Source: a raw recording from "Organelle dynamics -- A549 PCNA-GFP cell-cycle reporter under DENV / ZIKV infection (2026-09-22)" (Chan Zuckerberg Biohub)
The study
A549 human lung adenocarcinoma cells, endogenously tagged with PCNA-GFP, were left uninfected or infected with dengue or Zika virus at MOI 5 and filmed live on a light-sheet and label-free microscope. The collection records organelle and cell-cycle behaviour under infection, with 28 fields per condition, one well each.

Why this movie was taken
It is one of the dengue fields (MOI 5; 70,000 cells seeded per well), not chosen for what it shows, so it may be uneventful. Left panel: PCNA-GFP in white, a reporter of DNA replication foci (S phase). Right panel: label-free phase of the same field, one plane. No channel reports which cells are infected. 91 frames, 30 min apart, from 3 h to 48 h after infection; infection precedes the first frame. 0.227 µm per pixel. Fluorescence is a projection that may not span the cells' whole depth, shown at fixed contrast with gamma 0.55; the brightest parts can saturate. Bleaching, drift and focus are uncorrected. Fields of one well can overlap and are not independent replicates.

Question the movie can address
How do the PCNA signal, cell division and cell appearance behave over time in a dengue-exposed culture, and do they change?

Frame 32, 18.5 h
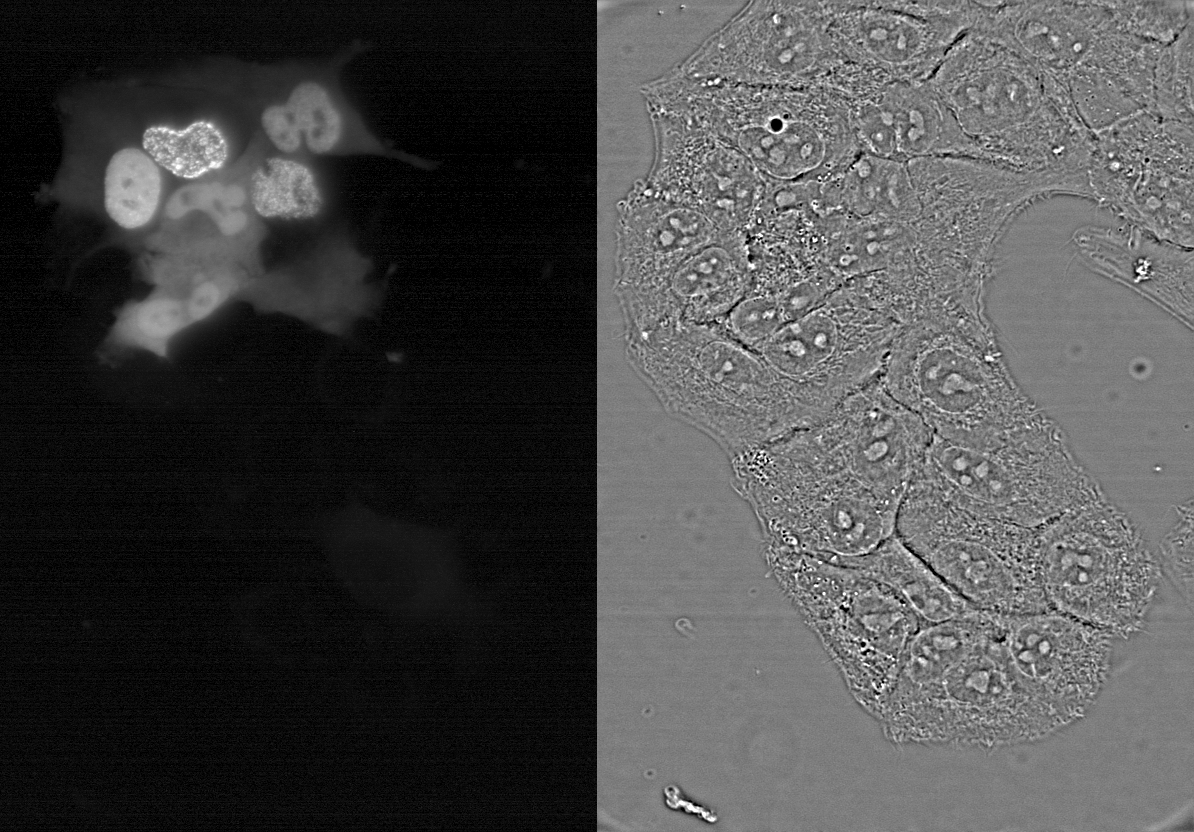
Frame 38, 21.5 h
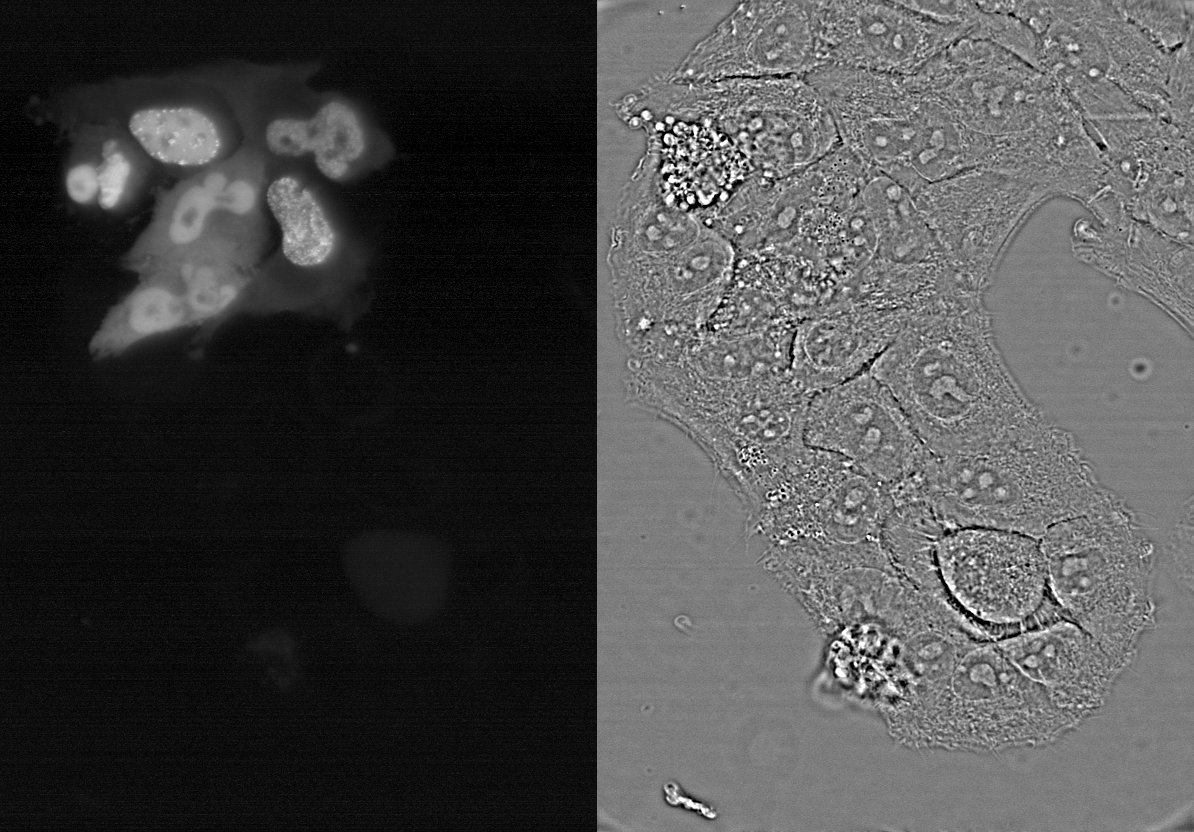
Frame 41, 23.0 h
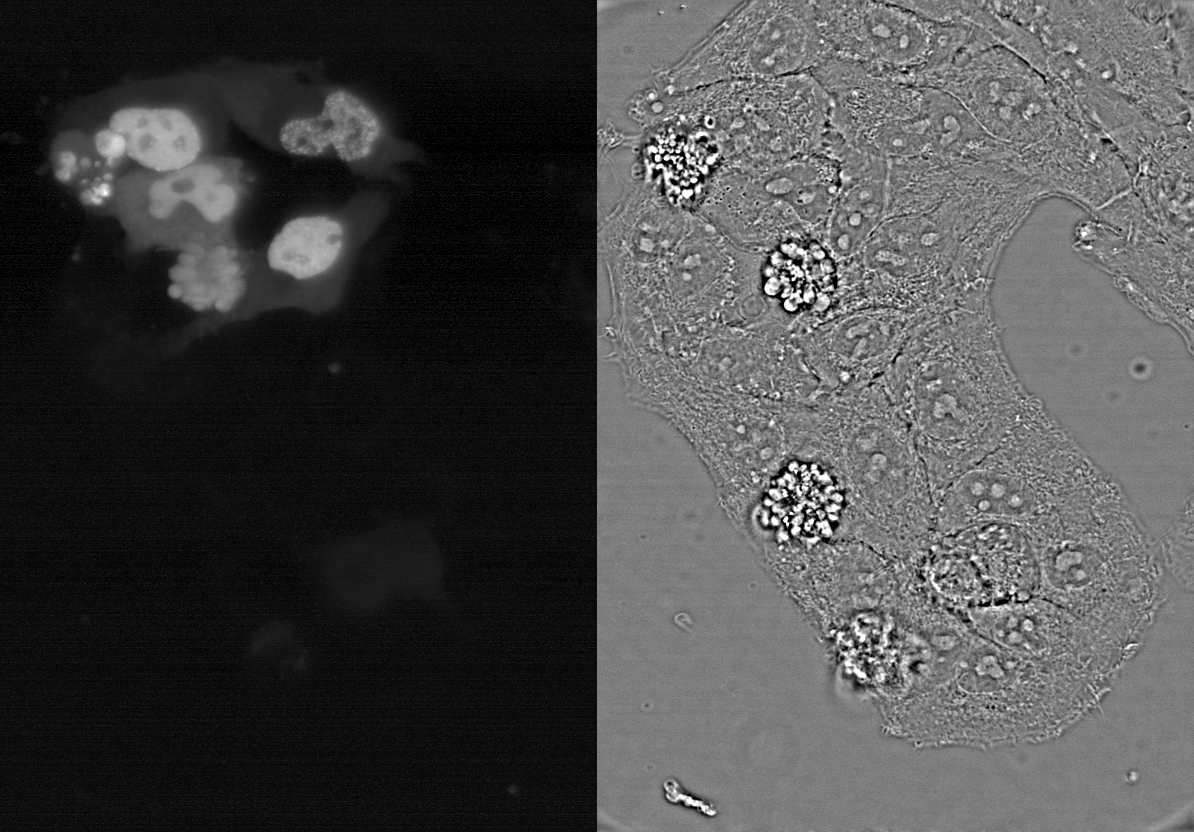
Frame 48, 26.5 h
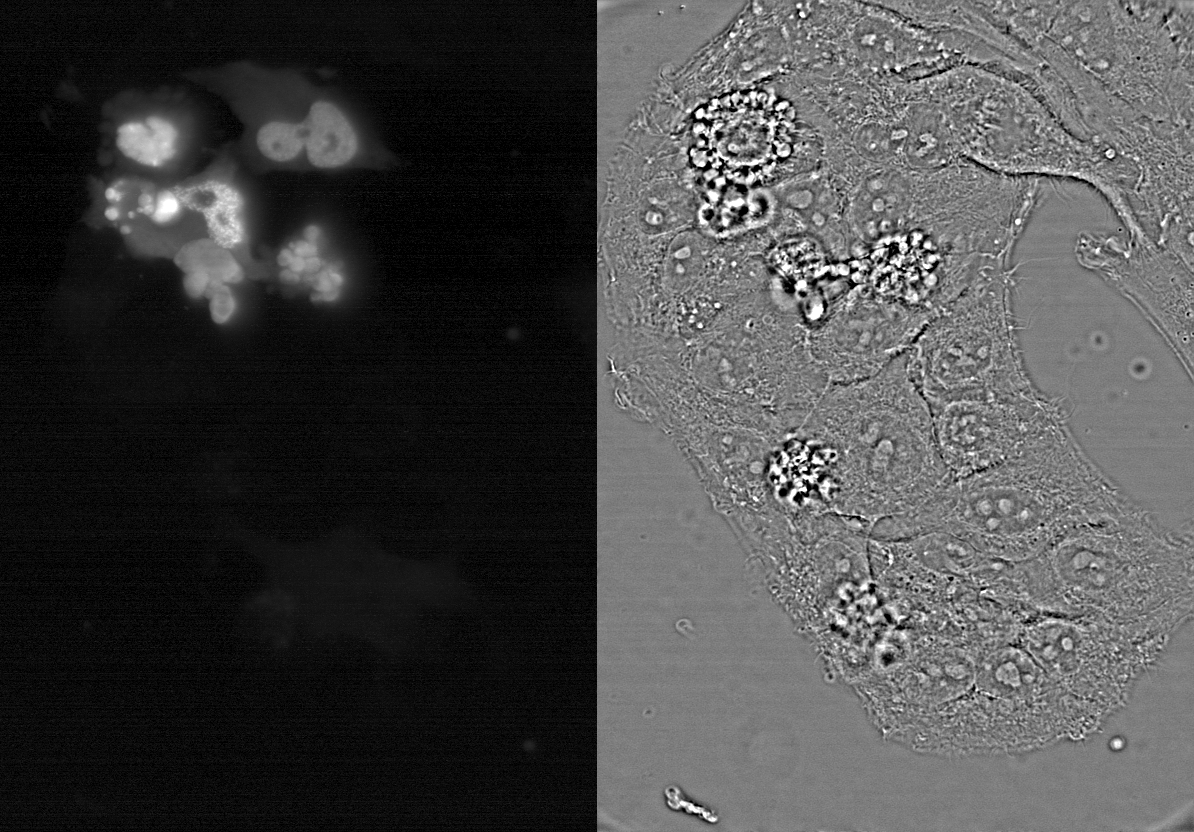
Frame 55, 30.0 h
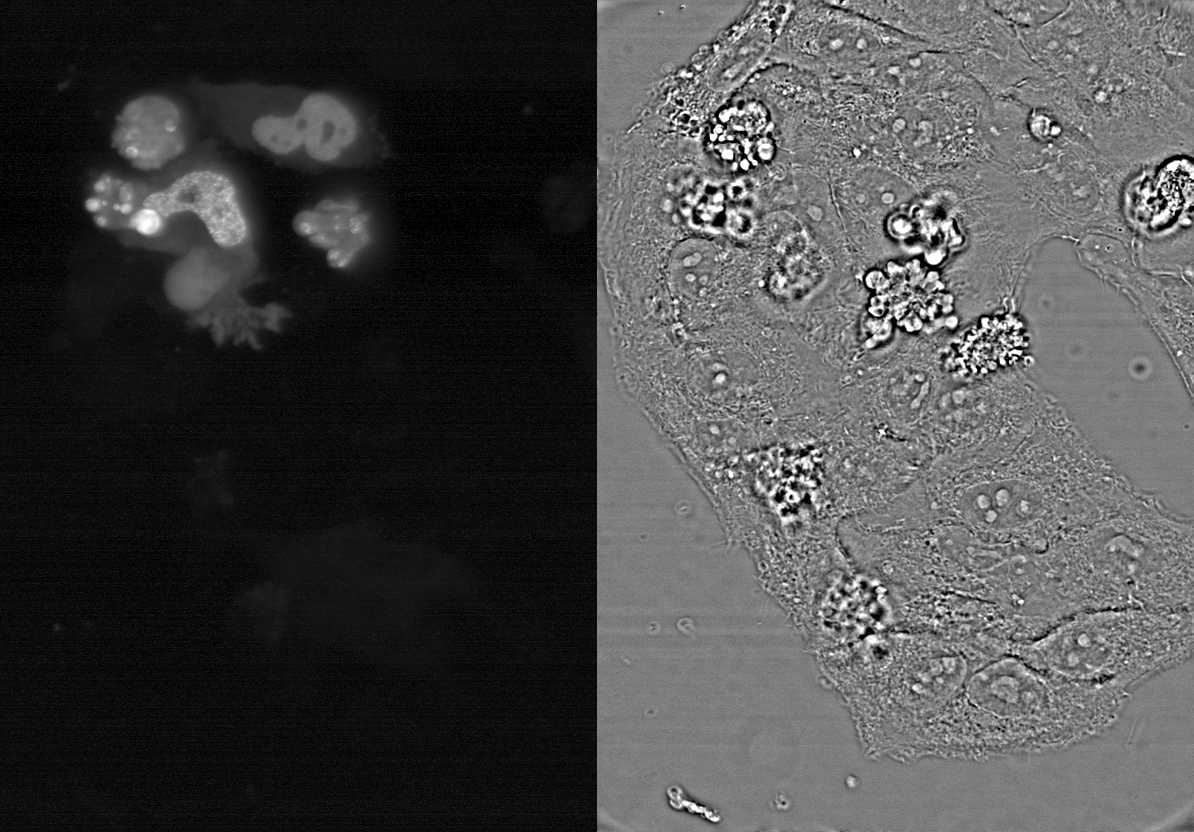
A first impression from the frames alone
Several nuclei go from dense fine PCNA foci to smooth PCNA without the coarse late-S pattern. The two cells that divided at 9 h passed through few, large PCNA foci (6.5 h) before becoming smooth, and the upper cell did so at about 20 to 21.5 h. The left cell, the lower daughter and the curved survivor still had fine, dense foci in the last frames before smoothing, and none of them later divided. The coarse stage lasted at least an hour in the reference cells, so 30-min sampling should catch it. Known S-phase order puts large foci on late-replicating heterochromatin. My inference is that clamps came off early (fork stalling or collapse, checkpoint exit, under-replicated DNA), so the 'G2' label may be wrong for these cells. Against a simple link to death, the upper cell showed the late pattern and still died.

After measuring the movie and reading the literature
DNA-copying spots vanish early in dengue-exposed cells
In two dengue-exposed fields, six of the seven cells whose DNA-copying spots disappeared after about 15 hours lost them without first showing the large late spots that all 22 scored uninfected cells showed, and five of those six lost them sooner than any timed uninfected cell.

The tests that would settle this, DNA content, EdU uptake, viral antigen, full-depth stacks and a second well, could not be run. What can be seen is when and how PCNA leaves its foci.

Foci normally start fine and end as a few large spots, when late-replicating chromatin is copied. The first reader saw three nuclei in a dengue-exposed field go from fine foci to smooth PCNA. The pixels bear this out. The left cell is densely focal at 17.5 h and smooth half an hour later; the lower daughter does the same at 22.0-22.5 h. The curved cell lacks a coarse stage but fades slowly. A fourth, unlisted, is the upper-right daughter, which dropped most foci in the same frame as the left cell, partly regained them four hours later, then lost them again. Field sharpness is constant and a neighbour stays focal, so it is not focus.

The pattern repeats in a second dengue field, in two neighbouring nuclei, one losing its foci gradually. Altogether 6 of 7 dengue exits after 14.5 h skipped the coarse stage, against 0 of 6 earlier ones and 0 of 22 in three uninfected fields. S phase lasted 12.5-16.5 h in 16 uninfected nuclei; 5 of 7 timed dengue nuclei fell below that, at 3.5-8.5 h, one of them counted to its pause. Late texture agrees (p=0.00002), but a coarse-contrast score over a longer window overlapped the controls for two skippers.

So replication probably stopped early in those five nuclei, and 'G2' may be the wrong name for them. This is inferred from PCNA alone. Against it, two skippers grew their nuclei normally, the curved cell had S of 12.5 h, and the upper cell finished normally. The early dengue exits began S before or around the start of filming, so they are imperfect controls.

The mechanism is untested. Hydroxyurea strips PCNA from foci within minutes, so loss of synthesis alone would suffice, without fork collapse (PMC11765805). A stress response peaking at 24 h is another candidate (PMC10653888, abstract only). Nor is it simply dying: two skippers fragmented 3.5-4 h later, but four stayed intact for 10-25 h, and the upper cell finished S and died anyway. Zika is mixed, two of five exits abnormal.

The projection could hide foci outside its depth, though it would have to do so only in late dengue cells and would not explain short S phases. Scoring was not blind, cells within a field are not independent, and one well per condition cannot separate virus from well. What is new beyond the drug work is its occurrence in a dengue-exposed culture.

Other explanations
1. Normal variation or 30-min sampling missing the coarse stage. Against: 22 of 22 uninfected exits show it at the same sampling, and sampling cannot shorten S to 3.5-8.5 h. About 5%.
2. Projection missing foci, or defocus. Against: constant sharpness, focal neighbours, same optics in controls, shortened S. The full stack was not available, so large foci outside the projected depth are not excluded. About 10%.
3. Prelude to apoptosis. For: left cell fragmented at f38 (3.5 h after smoothing), lower daughter by f48 (4 h). Against: 4 of 6 skippers lived on: upper-right daughter to f85, curved cell and the field 0090 pair intact and undivided at f91; the upper cell finished S and still died at f48. As sole cause about 15%.
4. Well, plating or light-dose effect instead of virus. Against: same imaging in the uninfected well; first dengue exits normal. One well each, so not excluded: about 25%.
5. Reversible checkpoint pause. For: the upper-right daughter regained foci after about 4 h. Against: the other five did not. Plausible for that cell.
6. Fork collapse, as the reader proposed: untested.

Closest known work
Nearest opened: PMC11765805 (passages). Live PCNA in HeLa, PC3 and DU145; hydroxyurea removes about 85% of focal PCNA within minutes, reflecting the drop in DNA synthesis, and foci return on washout. Same: S-phase nuclei lose PCNA foci early. Differs: drug, no virus, cells resume. Left as new: the same kind of early focus loss in a dengue-exposed culture without a drug, mostly without resumption.
PMC13462168 (opened, passages): DENV-4 induces gammaH2AX and suppresses DNA-repair and replicative polymerase transcripts at about 5 days. Same: dengue and genome maintenance. Differs: bulk, late, other cells, no S-phase imaging.
PMC10653888 (not opened, abstract): PKR-dependent eIF2alpha phosphorylation peaks at 24 h in dengue and Zika infection, with translation arrest only for DENV4. Similar timing; no replication foci.
PMC9093132 (not opened, abstract): Zika, DNA damage and unscheduled mitosis in neural progenitors.
PMC5473577 (not opened, abstract): rotavirus S/G2 arrest.
PMC3447815 and PMC5464964 (not opened): normal early, mid and late PCNA patterns; PCNA as cycle reporter.

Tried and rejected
The first segmentation run returned nothing and was redone. Coarse-scale contrast over the last 6 S frames did not separate two skippers from controls, because early-S foci are also clumped, and it was depressed by saturation; the last 4 frames were used instead, a choice made after seeing the data. Defocus was tested and rejected. Nuclear area was too noisy to stand in for DNA content. 'Skipping means imminent death' was rejected for 4 of 6 skippers. A field-wide synchronous stop was not supported: the upper nucleus kept its foci at f31.

